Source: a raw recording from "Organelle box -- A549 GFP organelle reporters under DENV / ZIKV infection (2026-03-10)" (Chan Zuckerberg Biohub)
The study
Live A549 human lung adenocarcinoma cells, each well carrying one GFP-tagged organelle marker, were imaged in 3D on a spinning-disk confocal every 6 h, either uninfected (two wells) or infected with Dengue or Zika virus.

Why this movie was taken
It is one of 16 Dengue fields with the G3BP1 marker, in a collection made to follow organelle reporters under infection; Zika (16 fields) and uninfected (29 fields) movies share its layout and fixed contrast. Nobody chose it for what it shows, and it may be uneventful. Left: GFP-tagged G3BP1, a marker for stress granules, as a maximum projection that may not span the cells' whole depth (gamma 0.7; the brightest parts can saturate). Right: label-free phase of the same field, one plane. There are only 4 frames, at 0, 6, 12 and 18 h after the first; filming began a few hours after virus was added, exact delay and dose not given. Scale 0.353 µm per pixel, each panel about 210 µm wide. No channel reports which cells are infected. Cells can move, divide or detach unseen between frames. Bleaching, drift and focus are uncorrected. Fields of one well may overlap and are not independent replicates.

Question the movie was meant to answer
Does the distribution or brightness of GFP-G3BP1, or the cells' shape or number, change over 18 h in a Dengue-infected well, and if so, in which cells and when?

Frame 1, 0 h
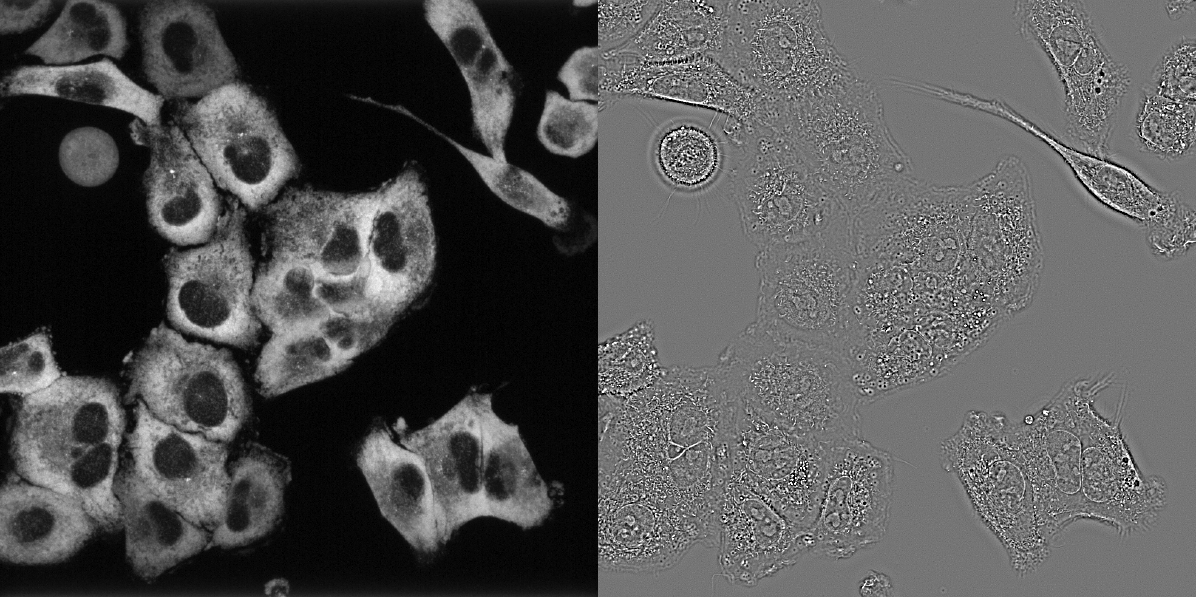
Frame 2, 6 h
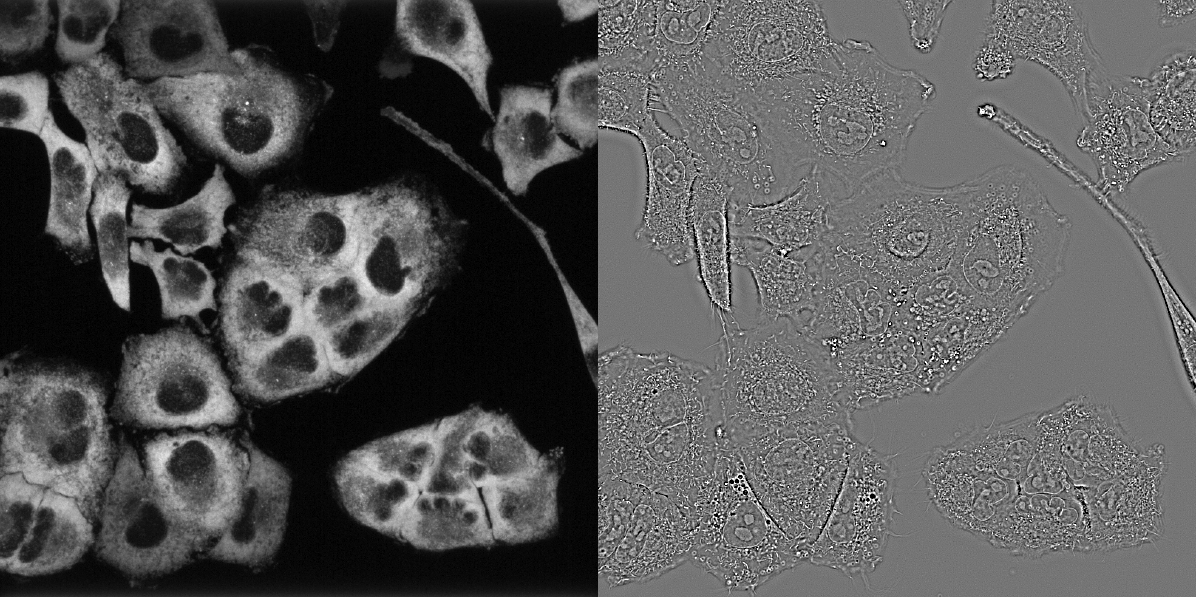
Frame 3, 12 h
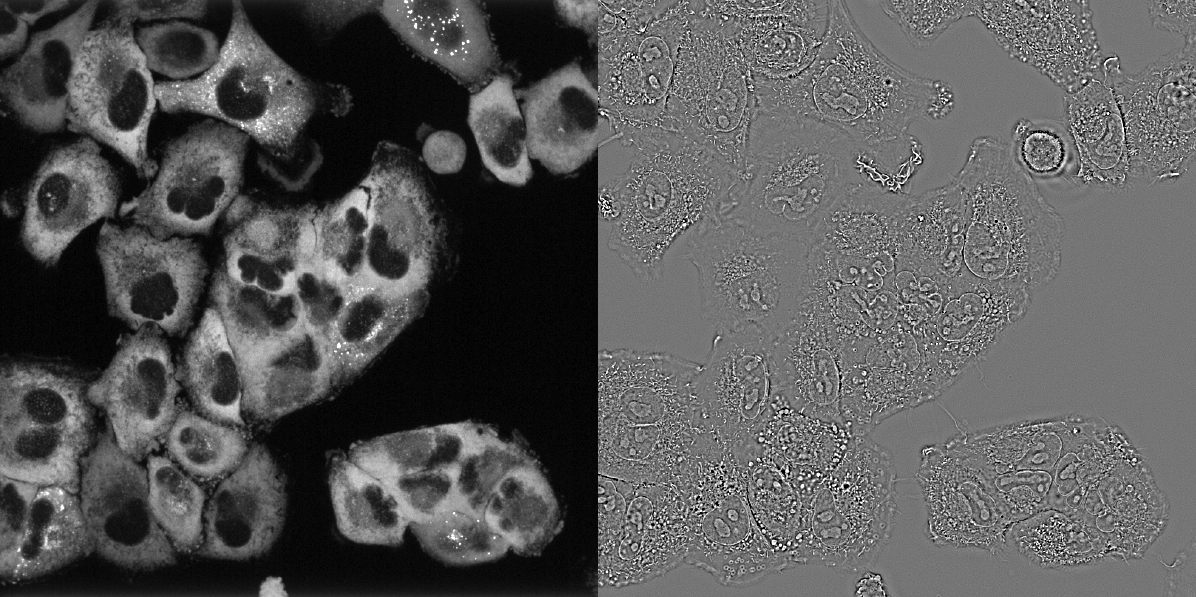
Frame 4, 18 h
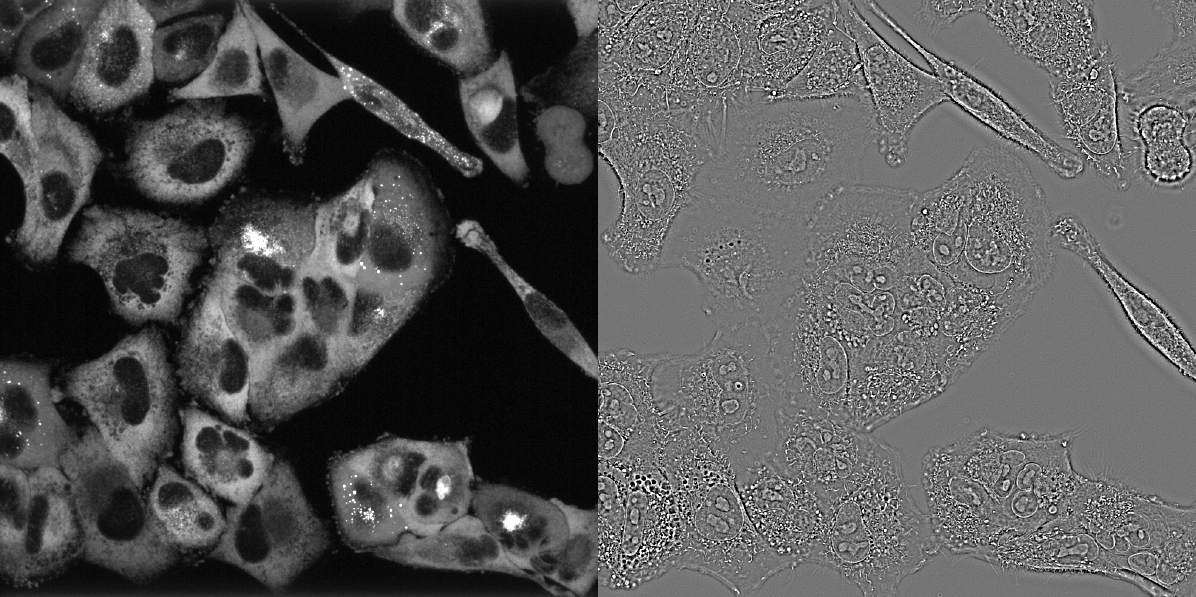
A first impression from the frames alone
A smooth G3BP1-rich patch marks the site where a dense granular mass appears 6 h later. At 12 h this cell holds a rounded, grain-free patch of G3BP1, brighter than the cytoplasm around it, against its lobed nucleus. At 18 h a saturated cluster of fine specks occupies the same place. Classical stress granules usually nucleate across the cytoplasm. Here G3BP1 may first be concentrated in one organised territory and condense there later. That territory could be a cell-centre compartment, an aggresome-like zone or viral replication membranes. The order of patch then cluster is seen; the causal link is inferred from one cell and two time points.

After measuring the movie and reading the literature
Smooth G3BP1 patch before a granule cluster
In one cell of a Dengue-treated well, a smooth round patch of the stress-granule protein G3BP1 beside the nucleus was followed 6 h later by a dense speck cluster in nearly the same place, but of 14 such clusters I checked only this one, and a weaker Zika-well case, showed a patch first.

The link from patch to cluster is not established. No marker or z-stack exists to test it, and the count goes mostly against it: of 14 dense clusters checked in four virus fields, one had a clear smooth patch in the preceding frame, one a weak patch, eight none, and four were already granular. The cells were picked by eye, and identity over 6 h is uncertain for several.

The observation itself holds. At 12 h the upper-left island cell has a round, grain-free G3BP1 patch about 10 µm across beside its lobed nucleus, 0.45 against 0.12-0.13 nearby. Its texture is like smooth cytoplasm. At 18 h a partly saturated cluster lies 3.7 µm away, 41% of it overlapping. Against its being special, a neighbouring band is brighter (0.61), and one reference point gives a ratio of 0.97. Chance overlap in the free juxtanuclear zone would be 6-11%, or 15-21% if crude registration is trusted.

The weaker case is in ZIKV_6. At 6 h a small smooth patch sits in the nuclear hollow, and at 12 h a fine cluster lies 5.6 µm away. That cell already held many specks, and other parts of its cytoplasm were as bright or brighter.

Smooth domains without a follow-up occur at 18 h in the main field and ZIKV_6. I saw none in two uninfected fields, but my detector was too unspecific to prove absence: it gave uninfected false hits above the target.

Granules go with the virus wells: at 12-18 h, 51-129 strict puncta per frame in four virus fields, 0-7 in two uninfected; at 0 h, 2-12 in all. DENV_6 already had 83 at 6 h. One well per virus and possibly overlapping fields mean these are not independent replicates.

The most likely reading is G3BP1 gathering in the one-sided compartment flaviviruses form by the nucleus, with specks later in or beside it. This is inference. The nearest paper opened, PMC6613768, shows G3BP1 at ZIKV dsRNA sites in fixed cells; PMC13288479 shows one-sided WNV and ZIKV compartments in A549; PMC10754076 shows perinuclear compartments for DENV. Only the live order is left as new.

Could the data handling produce it? A projection that may miss part of the cell could make thicker or organelle-poor cytoplasm look like a patch, or stack separate layers. Saturation hides the cluster's true brightness, and 6 h steps hide short stages and movement. Z-stacks every 5-10 min with an ER marker, then dsRNA staining, would decide. The record reports none of this.

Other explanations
1. Thicker or organelle-poor cytoplasm, cluster independent (about 30%). For: patch level below ordinary neighbouring cytoplasm, coarse phase granules around it. Against: the (485,108) domain is about 1.9-3.0 times three cytoplasm points of its own cell, though that is another cell. The projection cannot exclude it.
2. Stress granules or RNase L-dependent bodies gathering at the cell centre, unrelated to the patch (about 15%). For: 12 of 14 clusters had no patch in the preceding frame, 4 of them already granular. Against: overlap is closer than the 6-11% zone null, but n=1.
3. Overlapping cell, debris or display artefact (about 5%). Against: no separate phase outline at the patch; saturation affects the 18 h cluster (34%), while the 12 h patch mean is 0.45.

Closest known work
Nearest: PMC6613768 (passages opened): G3BP1 diffuse in mock Huh7 cells, strongly colocalised with dsRNA sites in ZIKV infection. Same: G3BP1 at a flavivirus compartment. Differs: fixed cells, ZIKV, no smooth-to-granular order.
PMC13288479 (passages opened): WNV/ZIKV replication vesicles cluster one-sidedly in A549 as vimentin-caged aggresome-like bodies; G3BP1 granules in about 30% of WNV-infected cells at 24 h. Differs: not DENV in the passages read, fixed, no zone-to-cluster tracking.
PMC10754076 (passages opened): live imaging of ER clusters converging into perinuclear main compartments in ZIKV, similar perinuclear compartments in DENV; G3BP1 not found in passages read.
PMC4081823 (passages opened): DENV-2 3'UTR RNA with G3BP1 in puncta, Huh7, 24 h, fixed.
PMC10830107 (passages opened): G3BP1-dependent condensation of WNV/ZIKV RNA; dsRNA aggregates adjacent to granules; wild-type A549 form RNase L-dependent bodies.
PMC10653888 (passages opened): eIF2a phosphorylation in DENV4/ZIKV A549 after 12 h, peak 24 h.
PMC5066959 (abstract only): rabies granules close to viral factories.
PMC12282152 (abstract only): arterivirus recruits G3BP1 to replication sites.
Left as possibly new: only the time order in live cells, clear in one cell.

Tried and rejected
Ring-contrast detectors mostly found cytoplasm wedges. Smooth counts above 1.4 over four frames: D4 6, D6 7, D2 1, Z6 4, U1_5 0, U2_11 2. The target (1.44) ranks 15th, below an uninfected false hit (1.56), so they do not separate virus from control; absence in uninfected fields rests on eye.
The cluster detector of a check was also unspecific (31 hits in uninfected fields; printout truncated in ZIKV_6), so clusters were chosen by eye from its 24 strongest hits and 8 more. They are D4 (513,521), (446,487), target; D6 18 h (98,436), 6 h (88,424), (249,143); D2 (37,438), (14,249), (177,113); Z6 (301,482), (497,310), (186,290), (459,576), (346,233). Patch seen: target and, weakly, Z6 (497,310). Already granular: D6 (98,436), Z6 (186,290), (459,576), (346,233). The rest: no smooth bright patch. Identity across 6 h is uncertain for several. Not blinded.
High previous-frame contrasts elsewhere (2.22, 1.80, 1.64) were existing clusters or a bright fragment.
A check gave no output. Low-threshold puncta were noisy; a check is used. Background points outside cells in a check (ratios 7-45) are discarded. Two D2 zones at 18 h gave ratios of only 1.1-1.2. Exact coincidence of patch and cluster is rejected. Correction to my first draft: strict puncta at 0 h are 2-12, not 3-12, and DENV_6 already had 83 at 6 h.

